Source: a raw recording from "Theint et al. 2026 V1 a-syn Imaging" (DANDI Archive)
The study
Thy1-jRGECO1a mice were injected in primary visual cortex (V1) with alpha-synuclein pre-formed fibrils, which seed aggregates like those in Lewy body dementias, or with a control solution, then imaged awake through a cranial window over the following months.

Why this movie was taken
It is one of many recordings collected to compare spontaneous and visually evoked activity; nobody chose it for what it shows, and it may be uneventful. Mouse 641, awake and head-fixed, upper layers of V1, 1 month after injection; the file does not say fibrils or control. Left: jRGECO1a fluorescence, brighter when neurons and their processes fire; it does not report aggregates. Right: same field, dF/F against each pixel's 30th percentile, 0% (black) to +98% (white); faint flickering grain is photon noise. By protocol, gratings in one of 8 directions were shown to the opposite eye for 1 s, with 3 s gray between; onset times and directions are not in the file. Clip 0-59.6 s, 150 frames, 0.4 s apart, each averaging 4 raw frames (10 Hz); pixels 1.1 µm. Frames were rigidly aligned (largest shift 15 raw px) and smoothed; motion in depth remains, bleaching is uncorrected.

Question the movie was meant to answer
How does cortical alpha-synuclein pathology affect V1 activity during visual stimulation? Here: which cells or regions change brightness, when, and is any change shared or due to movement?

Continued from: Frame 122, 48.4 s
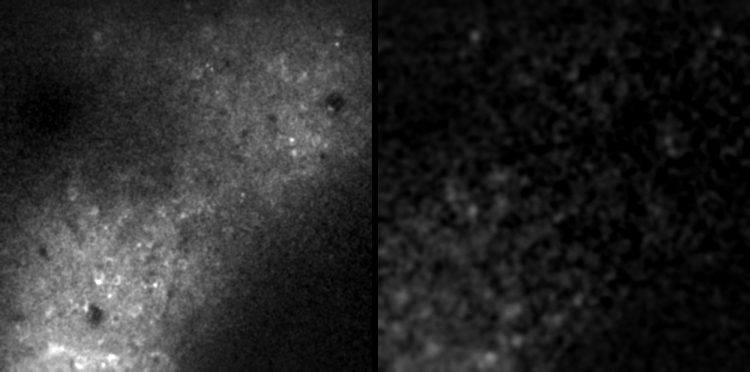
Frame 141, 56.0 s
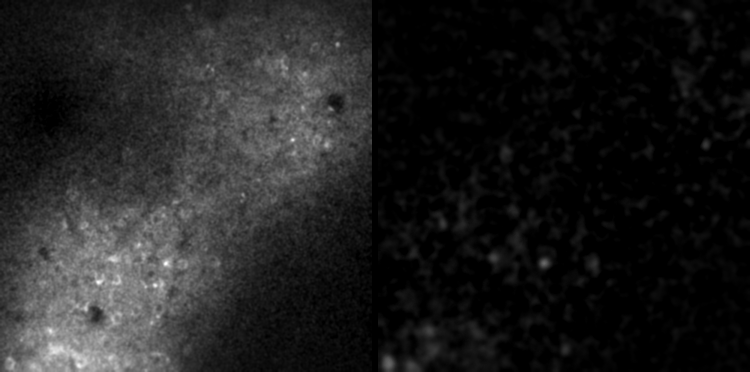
The V1 population drops into its deepest lull, then recovers in modest shared rises with sparse activity in a few neurons between them. At 49.6 s both patches and even the dim flanks lie below baseline, and the main patch reaches about −17% at 50.0–50.4 s. The tissue is still and the rings are sharp, so this follows the strong event as lost synaptic drive, perhaps with some dimming by extra blood; movement is unlikely. A soma at the main patch's outer margin and two distant spots stand out alone, then are gone by 50.8 s.

Neuropil lifts by about 12% at 51.6–52.0 s, mostly in the main patch, dips sharply at 53.2 s, and lifts again by a similar amount at 55.6 s, fading by 56.0 s. At 54.8 s a soma beside the familiar ring pair becomes bright while both rings remain visible, favouring its own spiking. By 56.0 s it is back to baseline and a different soma, toward the inner margin, is bright. A cell at the patch's outer corner is raised at 53.6, 54.8 and 56.0 s, so it may be firing repeatedly.

The lower-margin ring brightens at 50.8 and 52.0–52.4 s and fades by 53.2 s, as a firing cell would. Both shared rises keep the 4 s beat without any movement, which supports a visual drive.

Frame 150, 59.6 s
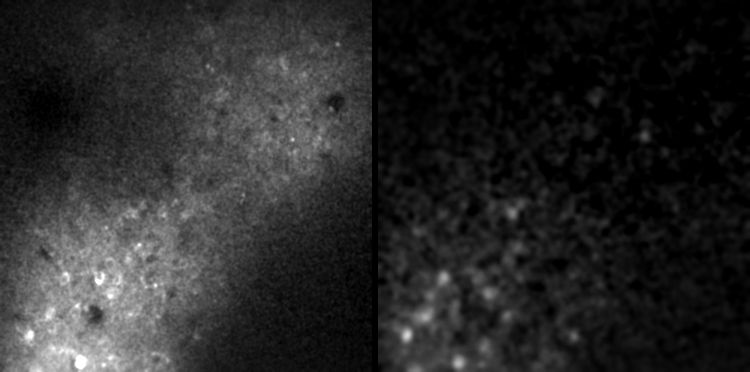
The V1 population goes through one more lull, then ends the clip in a strong shared activation. At 56.8 s a neuron beside the 56.0 s soma brightens as a clear ring, favouring its own calcium influx. By 57.2 s both patches and the flanks sink below baseline, although the familiar ring pair stays visible. A few bridge and distant-patch cells then brighten separately at 57.6 s and fade by 58.4 s.

Neuropil rises from 58.8 s and at 59.2 s is about 20% above baseline in the main patch, weaker beyond, with several somata intense. One ring-pair cell is very bright while its partner is indistinct; at 59.6 s both are rings again and that cell has lost more than half its signal. Display clipping hides its nucleus at the peak, so the change is probably calcium. The filled soma beside the pair does reappear at 58.8–59.2 s, as it did with earlier movements, so a brief depth shift probably accompanies this activation, perhaps as the mouse moves.

Two somata toward the lower margin stay bright while main-patch neuropil persists and distant neuropil falls, favouring real local activity. The rise comes just under 4 s after that at 55.6 s, as a grating would predict; running could strengthen it.

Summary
Thy1-labelled excitatory neurons in upper V1 report spike-driven calcium in their somata, while neuropil pools the activity of many dendrites and axons. Over the minute this population rose and fell together about every 4 s, peaking near 0, 4, 7–8, 11.6, 16, 20, 24, 28, 32, 35.6, 39.6, 43.6, 48, 52, 55.6 and 59.2 s. With the tissue still, most later rises were modest (main-patch neuropil 11–18%; 22–28% at 0 and 4 s). The largest, 32–41% at 6.8–8.4, 16.0, 20.0, 30.4–32.4 and 47.6–48.0 s, came with or close to tissue movement. Lulls followed, deepest at 22.8, 34.4 and 50.0–50.4 s. Different somata dominated from moment to moment, as expected if common input meets differently tuned cells.

The tissue moved near 5–7.6, 16.8, 20, 31.2 and 45.6–46.4 s, and slightly at 59.2 s. Some turnover then is focus, such as the filled soma beside the ring pair. Between these episodes the plane was steady, and rapid brightening and fading fit spiking and a sensor that halves in 110–180 ms in these lines (PMC6181368).

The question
On how alpha-synuclein pathology affects V1, this movie gives no answer: treatment, aggregates and a matched comparison are absent. On visual drive, it gives good though indirect evidence. The 4 s component holds about a quarter of the field's variance after slow trends are removed, in both halves of the clip. It recurs in grating recordings of this mouse at 3 months and of mouse 284, but not field-wide in mouse 649, and explains about 2% or less in two black-screen recordings. Above local neuropil, 17 of 166 spots here keep the 4 s beat (p<0.01), against 0 of 254 and 1 of 113 under a black screen. The clearest, beside the dark hole, fires at 0, 8.4, 11.6–12.4, 19.6, 40 and 44 s and skips other cycles, as a direction-selective cell could. Onsets and directions are missing, so tuning cannot be read. The 30.4 s event and the early start at 6.8 s fall off the beat and are more likely spontaneous or movement-linked. The field-wide lows come with steady focus, so movement does not explain them; lost drive, or dimming by blood (PMC12119086), could.

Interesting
1. Main-patch neuropil rises about twice as much as distant-patch neuropil (30.4 s: 32% against 10%), and at 59.6 s it persists while the distant patch falls. This could reflect retinotopic or local input, or unequal depth, labelling or optics. The dim flanks follow at roughly half strength, probably as scattered light. The difference is clear, its cause is not. Test: retinotopic mapping and volumetric imaging with a calcium-independent reference fluorophore.

2. Two influences seem to add: a stimulus-paced rise, and larger recruitment around movement. The distant soma bright at 6–8 s returns at 31–32 and 47 s, each time with movement, while the cell beside the hole follows the beat instead. Locomotion raises V1 visual responses in other work (PMC5030095), so the distant soma may prefer running; focus is an alternative. I am fairly sure of the two patterns, unsure of the cause. Test: wheel, pupil, stimulus-trigger and reference-channel recordings, with depth tracking.

3. Tiny bright puncta, especially in the distant patch, stay in place from 0.0 to 59.6 s with little dF/F. Thy1-jRGECO1a mice accumulate the sensor in lysosomes (PMC6181368); lipofuscin is an alternative, and they are not evidence of synuclein aggregates. The persistence is fairly secure, the identity a guess. Test: LAMP1 and phospho-synuclein staining of the same tissue, plus autofluorescence spectra.

